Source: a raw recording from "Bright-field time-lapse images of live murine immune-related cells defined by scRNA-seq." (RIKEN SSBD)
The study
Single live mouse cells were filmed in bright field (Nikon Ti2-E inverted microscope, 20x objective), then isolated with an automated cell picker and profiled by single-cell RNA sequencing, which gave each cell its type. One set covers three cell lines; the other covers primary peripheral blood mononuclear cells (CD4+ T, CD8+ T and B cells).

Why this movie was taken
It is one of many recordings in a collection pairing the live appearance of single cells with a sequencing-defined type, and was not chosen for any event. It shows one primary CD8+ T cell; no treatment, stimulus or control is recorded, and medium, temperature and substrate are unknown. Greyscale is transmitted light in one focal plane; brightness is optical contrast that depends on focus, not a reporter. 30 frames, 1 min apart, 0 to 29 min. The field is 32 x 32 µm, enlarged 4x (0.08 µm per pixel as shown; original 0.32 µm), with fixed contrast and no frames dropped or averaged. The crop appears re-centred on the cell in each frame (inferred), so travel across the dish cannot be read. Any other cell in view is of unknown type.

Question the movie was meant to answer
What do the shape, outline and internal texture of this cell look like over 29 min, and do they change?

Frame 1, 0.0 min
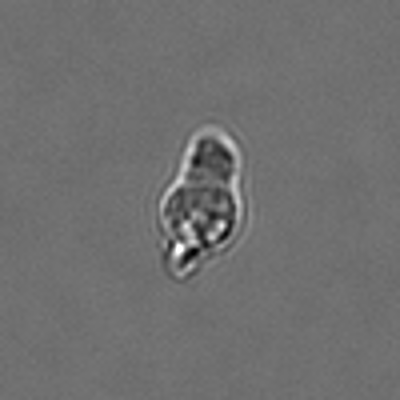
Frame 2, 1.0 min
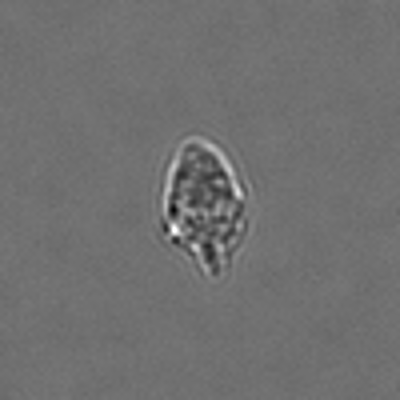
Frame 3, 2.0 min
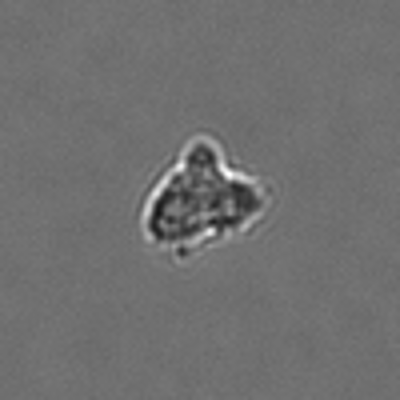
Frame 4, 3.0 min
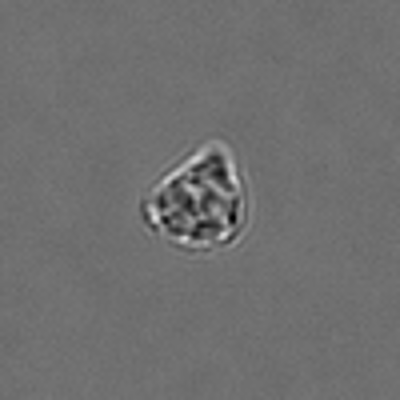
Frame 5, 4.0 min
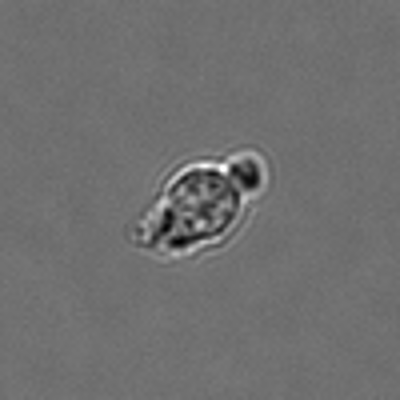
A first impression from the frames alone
Stalks and veils at the leading pole may be the same thin sheets seen edge-on and face-on. Seen: the pole shows narrow, very refractile rods about 2-3 µm long (12, 28 min) in some frames and faint, low-contrast fringes (5, 6, 16, 27 min) in others. At 25 min several bright ridges meet in a star, and at 28 min the rod continues into a bright line on the body. Established: leukocyte pseudopods away from a flat surface can be built from intersecting thin lamellae rather than solid fingers. Inference: a sheet viewed edge-on would be a bright rod and viewed flat would be a pale veil, so the apparent minute-by-minute replacement could partly be rotation of a longer-lived set of sheets. The notes treat stalks and veils as separate short-lived structures.

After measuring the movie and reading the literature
Rods and veils at a T cell's front
A mouse CD8+ T cell shows narrow rods in some minutes and ragged veils in others at one end; both could be thin membrane sheets of a kind already known from 3D imaging of similar cells, but one image a minute in one plane cannot show that they are the same sheets turning around.

The test that would decide this, fast 3D imaging of the same cell, cannot be run on these files. The tests that could be run give the rotation idea no support.

What is seen: one end of this CD8+ T cell shows narrow rods in 8 of 30 frames and ragged veils in 4 of 30, by the first reader's list. Four rods were measured: 0.5-0.7 µm wide, with 0.72-1.05 of the cell's own contrast. All four veils are real, but less faint than described, at 0.67-0.78. Repeated frames and saturation are ruled out; a crude focus proxy does not explain pole brightness. A single focal plane could itself turn one shape into two appearances, which is exactly the hypothesis.

The ragged end probably leads. Background shifts show travel toward it in 29 of 29 steps, about 10.6 µm/min. However, that end was identified by eye, two automated metrics failed in this movie, and drift may contribute. In a second CD8+ cell that turns, the fringe agrees with travel in 16 of 19 steps.

Are rods edge-on sheets? In an idealised optical model, thin filopodia are too faint and edge-on sheets can be bright enough. One frame of the second CD8+ cell holds a rod, a fan and an edge line together. Three results go against the simple picture. All four veils in the main movie are stronger than the model's flat sheet (0.18-0.42), a B cell's stalk, present in about 27 of 30 frames, is as bright as these rods, and at strong defocus the model separates nothing. A thick finger or a folded front stays open.

Do lasting sheets rotate? A rod follows a veil in 1 of 4 cases, as chance predicts. Pole texture is no more alike after one minute than after 5-13, allowing in-plane rotation, while a similar test finds memory in a quiet cell. Out-of-plane rotation is not covered. A contour test had too little power to count.

The nearest paper opened, PMC5614560, shows neutrophil-like cells building free-standing sheets and rosettes that live about 60 s and mostly collapse into filopodia-like lines, with similar sheets on Jurkat T cells. If these T cells behave alike (inference), few sheets outlast one frame interval.

So sheets or folds are plausible (about 55%), persistence with rotation is unlikely (about 7%), and mechanism is untested. Rods and veils were both seen in 2 of 3 CD8+ cells, partly in 1 B cell, and in neither quiet cell plate7_2 nor plate4_23. No source paper was found. What is new is only a bright-field example in primary CD8+ T cells.

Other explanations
1. Longer-lived sheets that rotate (the reader's claim): about 7%. For: nothing direct. Against: rods follow veils no more than by chance (1 of 4); pole texture is no more alike 1 min apart than 5-13 min apart even allowing +-60 degrees of in-plane rotation (0.358 vs 0.355), while a similar test detects memory in a quiet cell (0.671 vs 0.599); HL-60 sheets live about 60 s. Out-of-plane rotation, the kind proposed, changes the texture and is not tested by this.
2. Finger-like protrusions separate from veils: about 30%. For: narrow isolated rods; B-cell stalk in about 27 of 30 frames. Against: thin filopodia too faint in the model; ridges branch and run into the body.
3. Sheets collapsing into rods in sequence: about 30%, overlapping the best explanation. For: seen in HL-60 and RPE1. Against: rod follows veil in only 1 of 4 cases, chance level, although a 60 s lifetime would hide the order at 1 min.
4. Focus or halo differences: about 12%. For: contrast depends on focus, and veils have fringes. Against: no correlation with rim brightness; outlines differ.
5. Rear retraction fibres: about 8%. For: automated pole metrics failed in the main movie. Against: 29 of 29 steps go toward the pole judged ragged by eye; other2 16 of 19.

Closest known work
Nearest: PMC5614560 (opened in passages). HL-60 neutrophil-like cells, lattice light-sheet: pseudopods are free-standing thin sheets and interleaved rosettes that look like streaks in projection, live about 60 s, and about 75% collapse into filopodia-like lines; similar sheets on Jurkat T cells by SEM. Left as new: only that rods and veils compatible with this appear in unlabelled bright field in 2 primary mouse CD8+ T cells.
PMC9090490 (opened in passages): mouse effector CD8+ T cells in collagen, smooth uropod and dynamic front; passages read do not compare sheets with rods.
PMC8042924 (opened in passages): RPE1 Rac1 ruffles collapse into compact bright folds and unfurl with rotational motion; epithelial, optogenetic.
PMC11507850 (abstract only): ruffles with spike-like and veil-like parts.

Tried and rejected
Contour-memory test: null (0.02), but it missed 3 of 4 injected stalks (one of these, the fixed one, is removed by the mean subtraction) and the visible knob, so it does not count.
Texture-memory test: null in main, positive in quiet cell other3; the control used a whole-cell crop, and only in-plane rotation is covered.
Two automated ragged-pole metrics: both failed in main (0 of 2); in other2 one was weakly positive (63% before, 74% after) and the other clear.
Pole-sector brightness as a rod/veil discriminator: values overlap (rods 71-138, veils 82-105).
Automatic outline protrusions missed rods and veils.
Two seeded profiles missed their ridge: main 14 min and other2 frame 16.
Contrast as proof of sheets: undone by the equally strong B-cell stalk and by veils brighter than the model's flat sheet.
First motion estimate was capped by the overlap limit and redone.

